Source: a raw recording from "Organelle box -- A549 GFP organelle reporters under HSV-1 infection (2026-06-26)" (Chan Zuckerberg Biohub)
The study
Live A549 human lung adenocarcinoma cells, each well carrying one GFP-tagged organelle marker, are left uninfected or given mCherry-tagged herpes simplex virus 1 (HSV-1) at MOI 3 and imaged by spinning-disk confocal.

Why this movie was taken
It is one of 32 infected fields (wells B1, C1) filmed with this marker, alongside 9 uninfected fields (well A1); it was not chosen for what it shows and may be uneventful. Top left: GFP-tagged NPM1, a nucleolus marker, as a maximum projection that may not span the full cell depth. Top right: label-free phase, one plane. Bottom left: the virus's mCherry, which fills infected cells, one plane. Bottom right: Hoechst (DNA), one plane. Seven frames, at 0, 3, 6, 9, 12, 15 and 18 h after virus was added; 0.352 µm per pixel. Cells can move, divide or detach unseen between frames. Fluorescence is reduced in size and shown with gamma 0.7 at fixed contrast; the brightest parts can saturate. There is no correction for bleaching, drift or focus. Fields of one well may overlap and are not independent replicates.

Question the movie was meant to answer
Do the NPM1 signal, the DNA stain, cell shape and the viral mCherry change over 18 h after virus is added, and if so when and in which cells?

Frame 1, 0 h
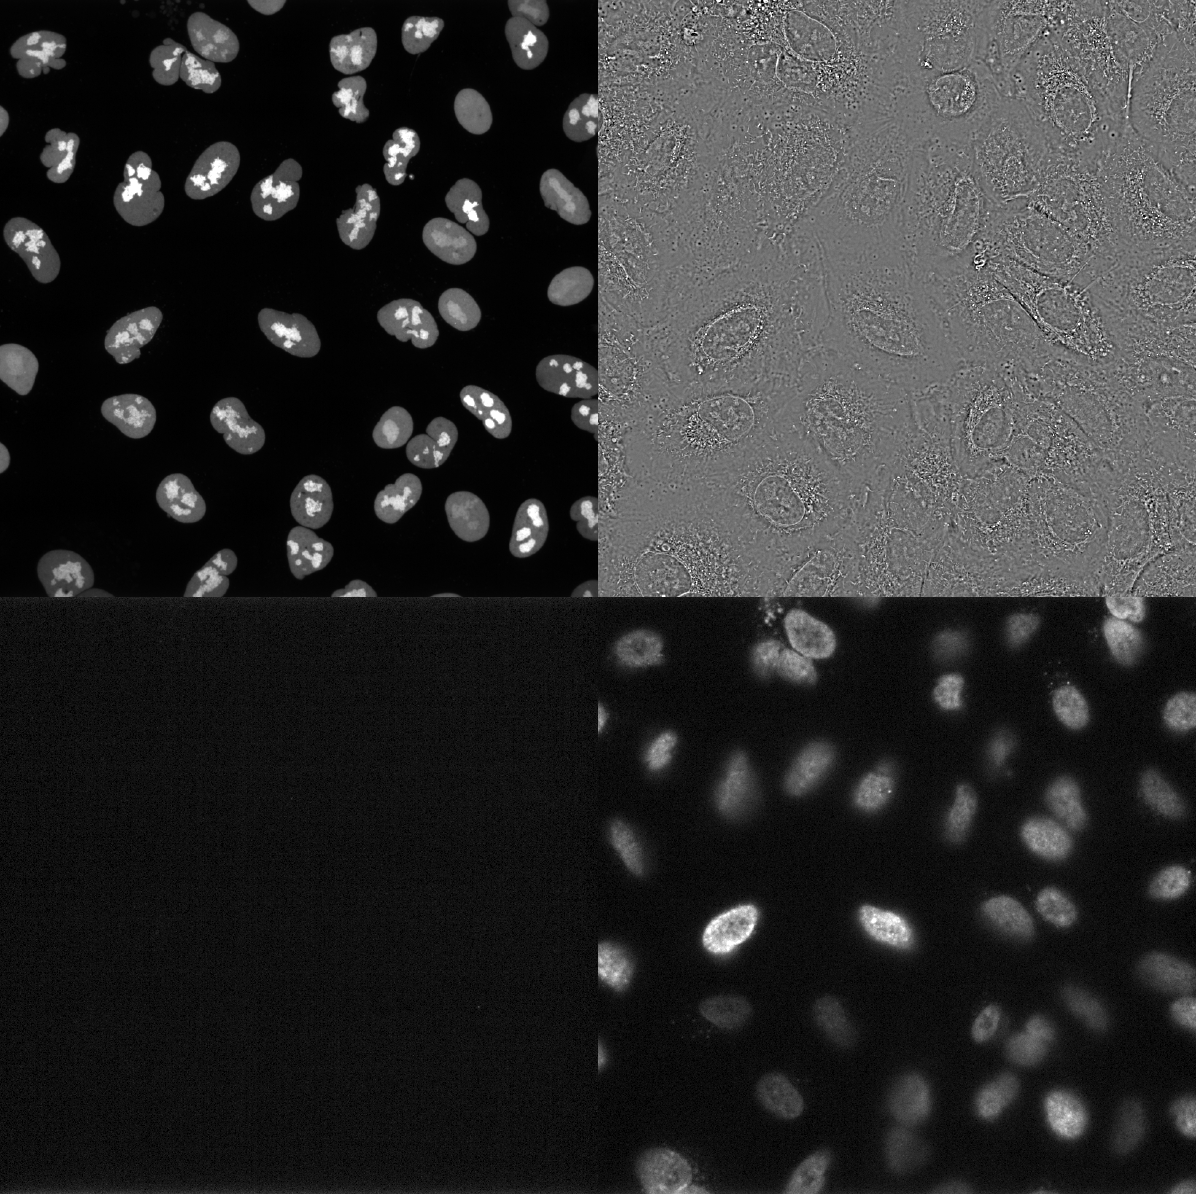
These A549 lung carcinoma cells are running normal interphase ribosome production, and viral expression has not yet begun. NPM1 concentrates in the granular component of the nucleolus, where it binds maturing rRNA and ribosomal proteins. It exchanges constantly with a nucleoplasmic pool, so its distribution reports nucleolar organisation. In most nuclei it fills several irregular, often fused nucleoli above a dimmer nucleoplasm. A minority already show weak nucleoli against a relatively bright nucleoplasm; with no virus signal, this probably reflects differences in cell state or tagged-protein level.

HSV-1 delivers its DNA through nuclear pores, then transcribes and replicates it in the nucleus. In other studies, growing replication compartments push host chromatin outward, and NPM1 and nucleolin leave the nucleolus. The experiment asks whether and when that happens here. At MOI 3, most cells should receive virus, but unevenly.

mCherry is at background, as expected before viral genes are expressed. Hoechst shows textured chromatin throughout nuclei, with no clear central clearing, though one plane leaves some nuclei blurred. Most cells are flat and spread. One near the top is rounded, yet it keeps distinct nucleoli, which argues against mitosis, when NPM1 disperses; it may be loosely attached.

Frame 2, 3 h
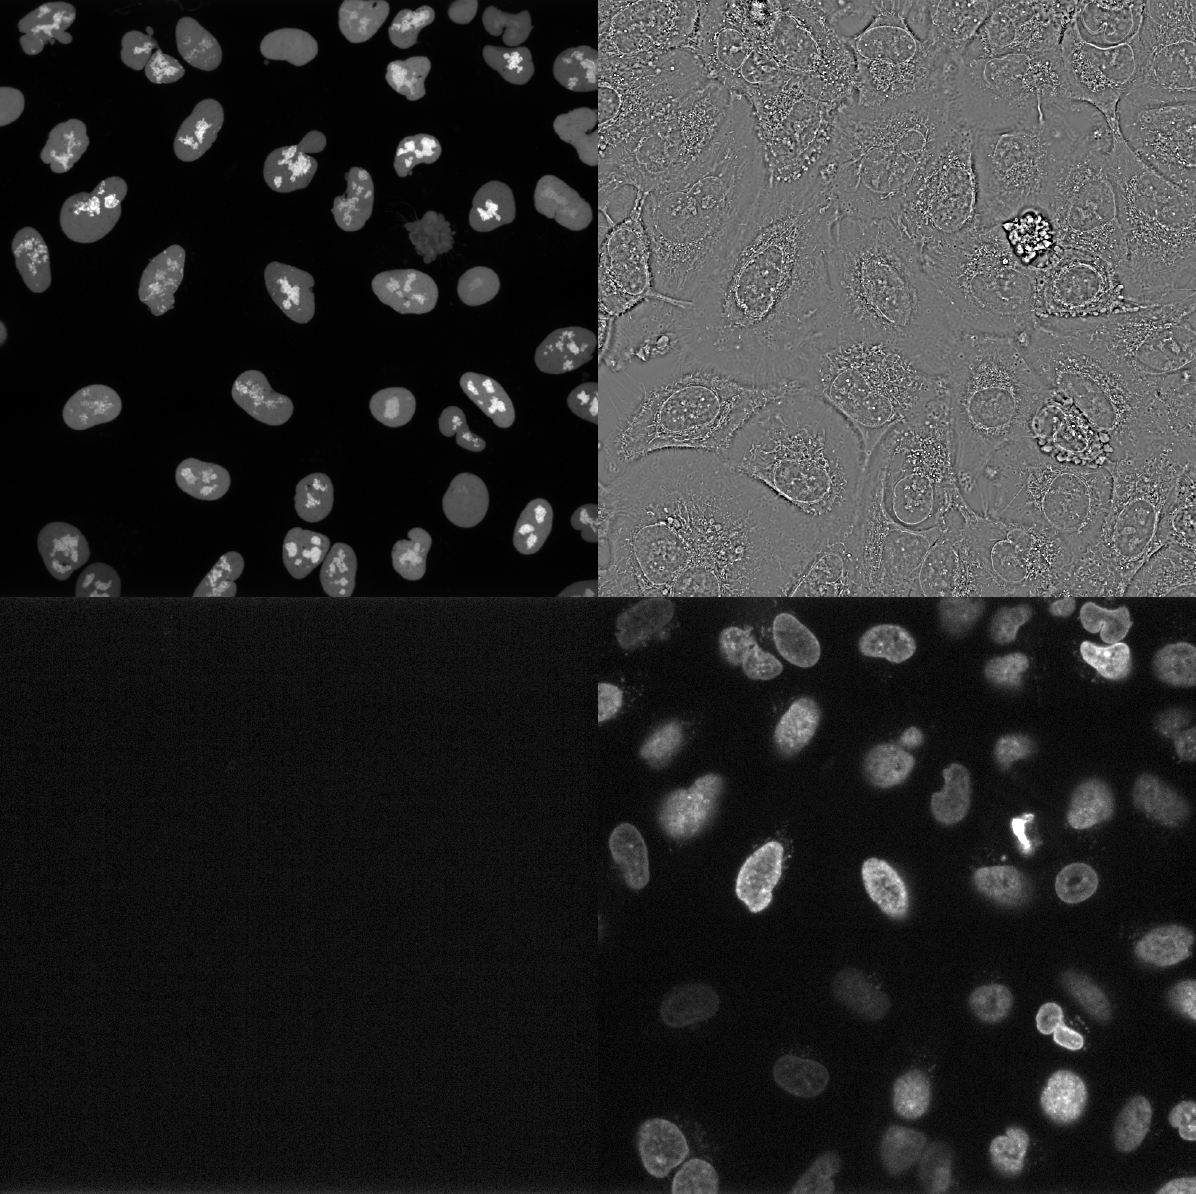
Nucleoli in many cells are loosening before any viral reporter appears. NPM1 bodies that were solid and smooth-edged at 0 h are now lacy or broken into small granules, and the contrast with the nucleoplasm has dropped in several. The nucleoplasm does not brighten in exchange. In some of the nuclei that began with weak nucleoli, NPM1 is now almost uniform. Other cells keep compact, bright nucleoli, so the response is uneven.

mCherry remains at background, but this doesn't exclude infection: in other work, HSV-1 immediate-early proteins are visible in nuclei by 2 h (PMC6832731), and the reporter also needs time to accumulate and mature. Uninfected fields imaged on the same schedule keep smooth-edged nucleoli at 3 h, so Hoechst and illumination alone are unlikely to explain the loosening. An early effect of infection, probably on rRNA synthesis or nucleolar cohesion, is more likely, although nothing here reports rRNA. Hoechst shows no convincing replication-compartment clearing.

One cell has rounded into a lumpy, blebbed mass with bar-like condensed DNA and dim NPM1 spread through it. It may be dying, but dividing uninfected cells also round, condense their DNA and disperse NPM1, so a normal or failing mitosis remains possible. Another blebs around a shrunken, bilobed nucleus yet retains nucleoli, suggesting stress or early death. Neither can be tied to virus yet.

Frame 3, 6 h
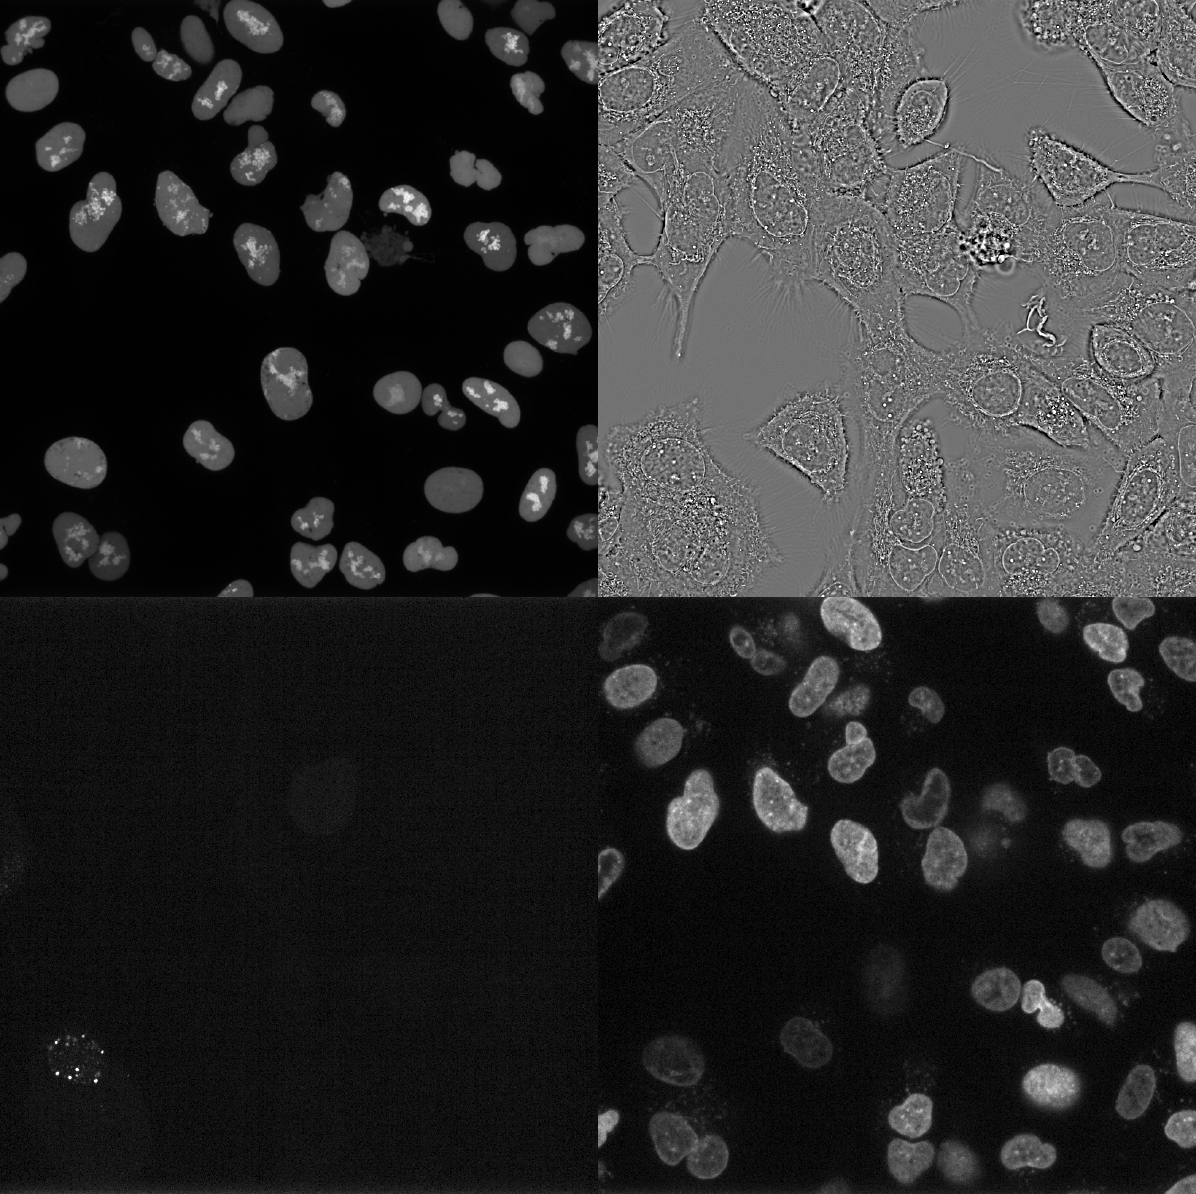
Infection is now detectable, and the nuclei of the first reporting cells look remodelled. One cell at lower left has mCherry foci scattered over its nucleus, where NPM1 is almost even and only small fragments remain near the edge. Faint diffuse reporter also fills the body below it, around two nuclei that still hold fragmented nucleoli. A notched nucleus beside the blebbed, rounded mass has faint diffuse mCherry, weak nucleoli pushed to its periphery, and Hoechst concentrated at the rim around a darker interior. A faintly reporting cell at the left edge also has rim-bound DNA and nearly even NPM1. The punctate cell's DNA is dim and hollowed. Together these fit viral replication compartments displacing chromatin and nucleoli, though one Hoechst plane can't prove it. The foci are unexpected for a cell-filling reporter; if mCherry is fused to a capsid protein, they may mark assembly sites or aggregates of the tagged protein.

Many reporter-negative nuclei have finer NPM1 granules, which uninfected fields do not show, so early infection is the likelier reading; others keep compact nucleoli. The cells have also retracted, opening gaps and leaving thin adhesion fibres, probably through weakened adhesion and cytoskeletal contraction. Uninfected cells spread over the same interval, so retraction also goes with infection. The blebbing cell with the bilobed nucleus has flattened and kept its nucleoli, which weakens my earlier suggestion of early death.

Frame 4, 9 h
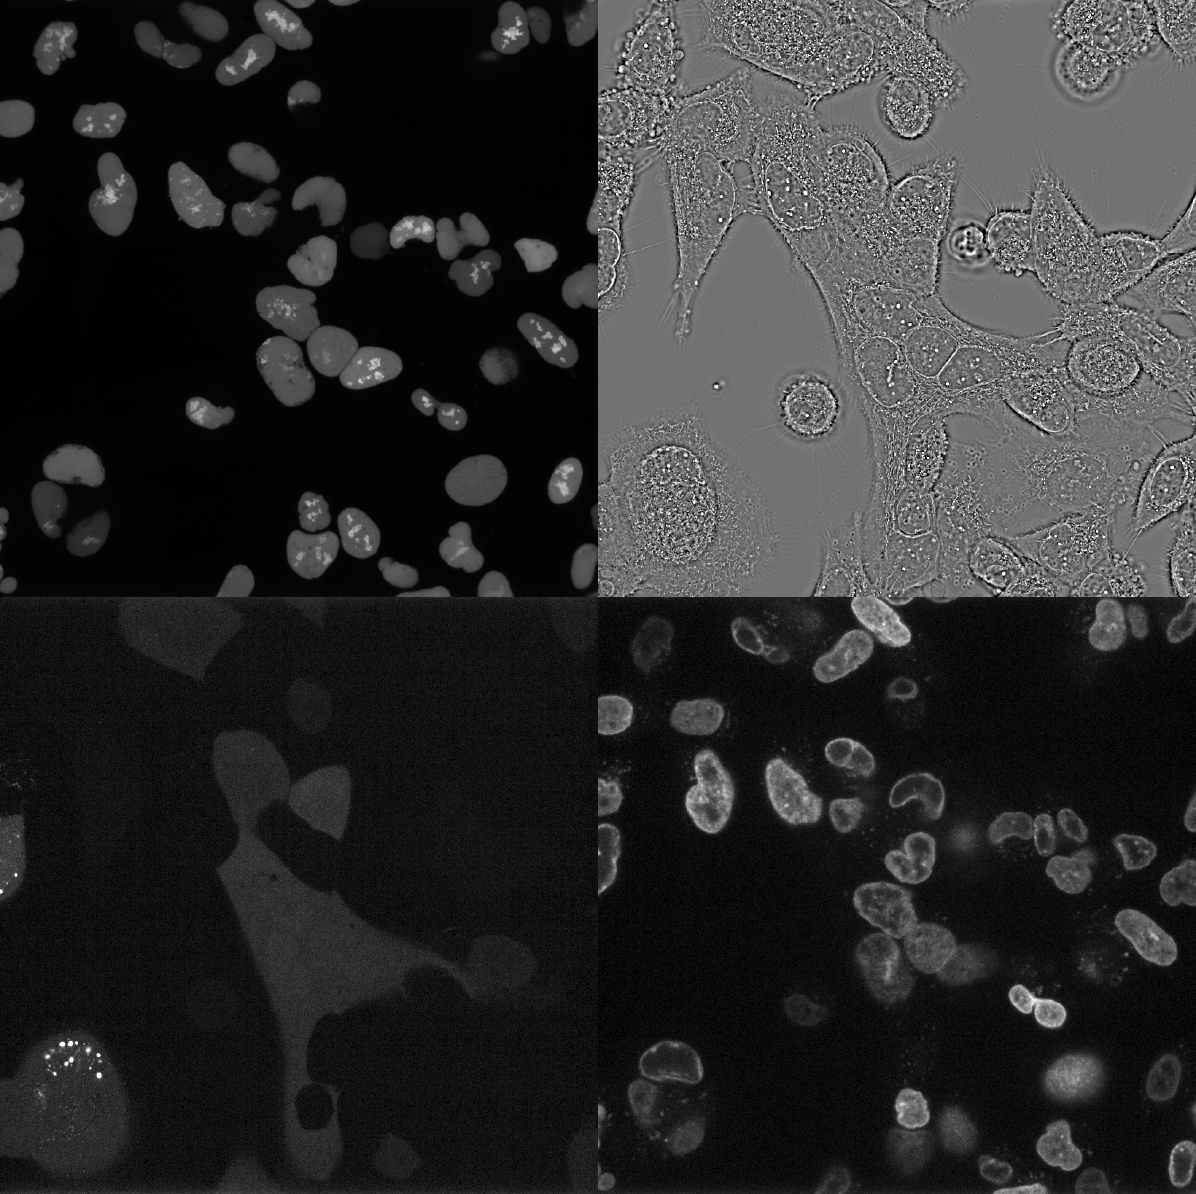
Infection is spreading through the cell layer, and infected cells appear to be fusing. In the centre, even mCherry fills one continuous cytoplasm around about four crowded nuclei, with no visible internal boundaries. At lower left, the reporter fills a body holding three nuclei around a granular centre. HSV-1 glycoproteins can drive such fusion, though tightly overlapping cells remain possible. Fusion would put nuclei at different stages in one cytoplasm: one central nucleus keeps bright nucleoli while its neighbours' are faint or fragmented.

Nuclear remodelling has advanced in the cells that reported first. The punctate nucleus and the notched one now have almost even NPM1 and rim-bound DNA around a darker interior, as does the nucleus at the left edge, strengthening the case for replication compartments. The notched cell's mCherry is brighter and diffuse, without foci, so foci are not a general feature of expression and their identity stays open. Foci have, however, appeared in the left-edge cell, and a faint cluster lies over a second lower-left nucleus.

More cells have rounded, including one with barely detectable mCherry and clear nucleoli, so rounding doesn't simply track reporter level.

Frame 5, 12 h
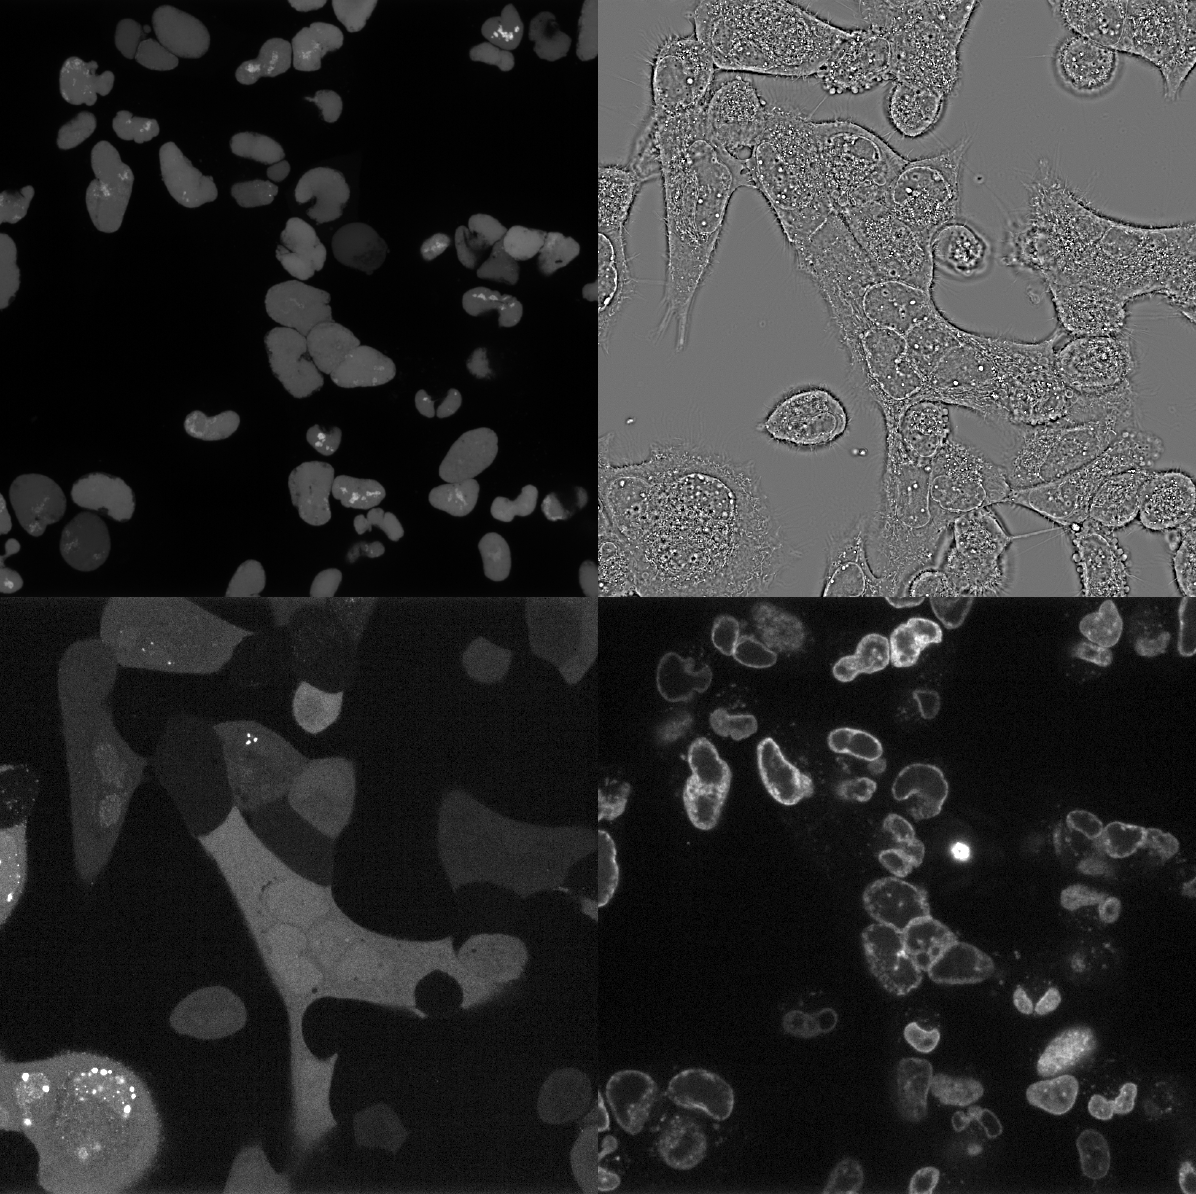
Nuclei in the fused central cell are converging on the same late state. At 9 h they differed. Now all four have almost even NPM1, with only small remnants in the one that had bright nucleoli, and their Hoechst is confined to rims and strands around dark interiors. Their shared cytoplasm is brighter with mCherry. This strengthens the case for fusion, probably with viral proteins reaching every nucleus, though separate infections could also have caught up.

The lower-left body is moving the same way: mCherry foci, previously prominent in one nucleus and faint in a second, now lie over all three, although two still hold NPM1 remnants. Foci have also become visible in more infected cells. They do not simply mark a late stage or strong expression: the central nuclei are fully remodelled and bright with reporter yet almost free of foci, whereas the first punctate nucleus had them when its reporter was faint. Nuclear capsid assembly could produce them, but so could aggregates of a tagged viral protein, as reported for some tagged capsids (PMC3432071).

The isolated rounded cell has gained mCherry while losing much of its nucleolar NPM1. On the right, crowded nuclei with mostly diffuse NPM1 share an mCherry-positive body, possibly a second syncytium. Cells with little reporter often still keep nucleoli.

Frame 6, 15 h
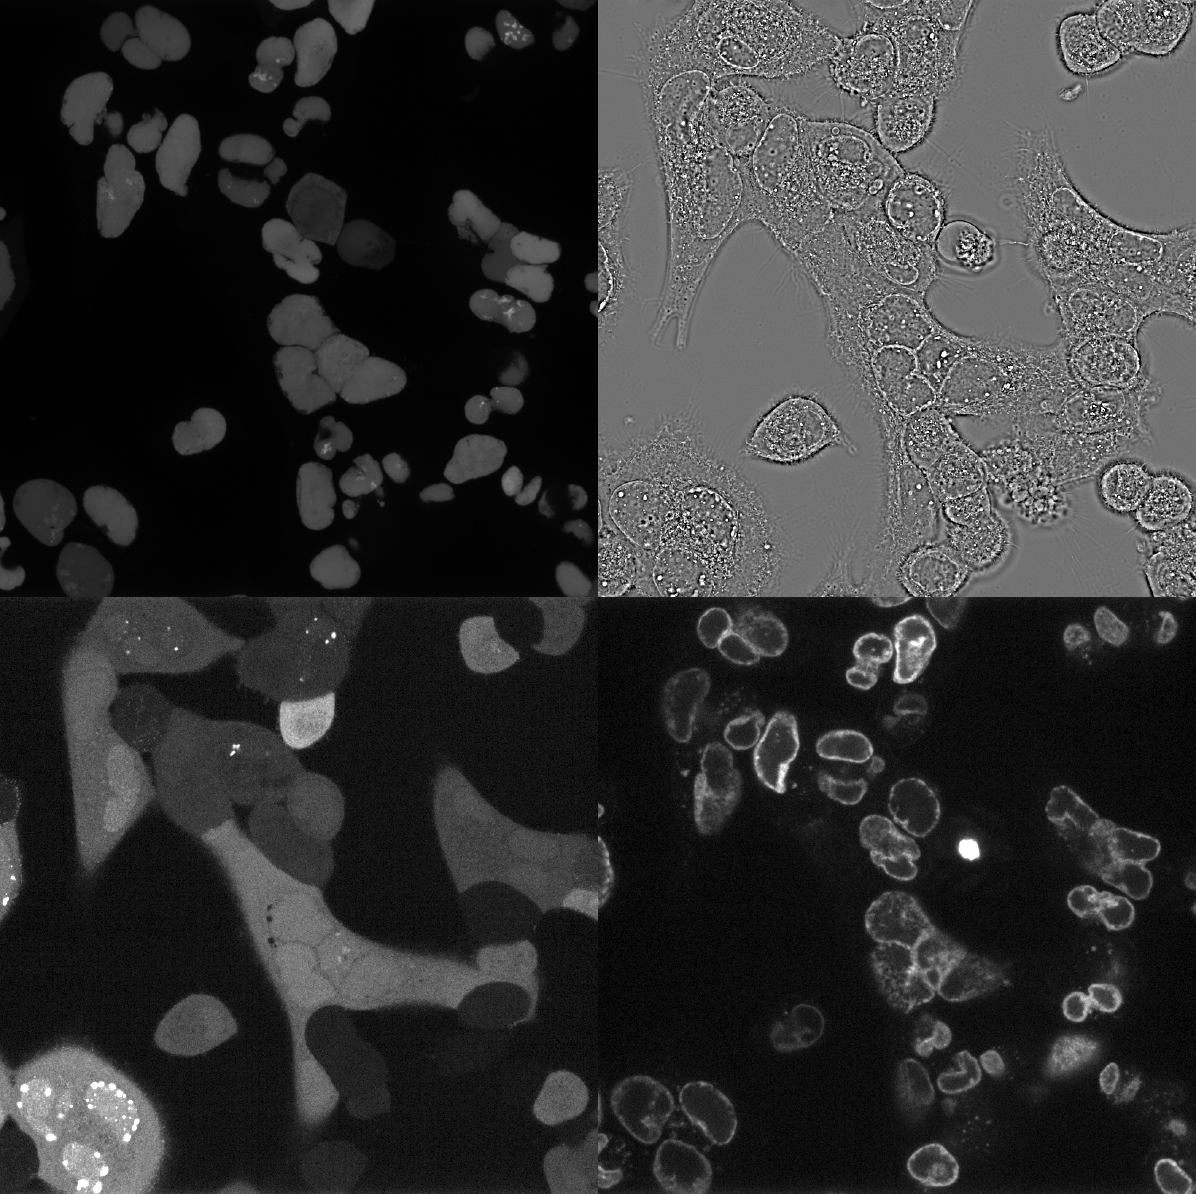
Loss of nucleolar NPM1 is now close to field-wide. About four in five nuclei hold nearly even NPM1, and the isolated rounded cell has lost nearly all its nucleolar signal. The nucleoplasm has dimmed rather than brightened as nucleoli emptied, more than in uninfected fields, so NPM1 is probably being lost as well as redistributed, although the maximum projection hides signal spread through depth. Brighter reporter goes with more even NPM1 only loosely, and several dim-mCherry cells are also diffuse. One low-reporter cell below the right-hand body still keeps nucleolar remnants although its Hoechst already outlines dark interiors, so chromatin can reach the rim before NPM1 is fully dispersed. Such rims are more widespread, consistent with expanding replication compartments.

In the upper centre, a dim cell and its brighter, foci-bearing neighbour were separated by a sharp mCherry boundary at 12 h and now match. This is not good evidence for fusion: the dim cell has risen to slightly above its neighbour's earlier level while the neighbour has barely changed, so it may simply have caught up. Other contacts, including those with the central syncytium, keep sharp steps.

Foci have enlarged over the lower-left nuclei, become bright in a top cell and begun faintly in one central nucleus. More cells have rounded, and one cluster is blebbing, possibly dying.

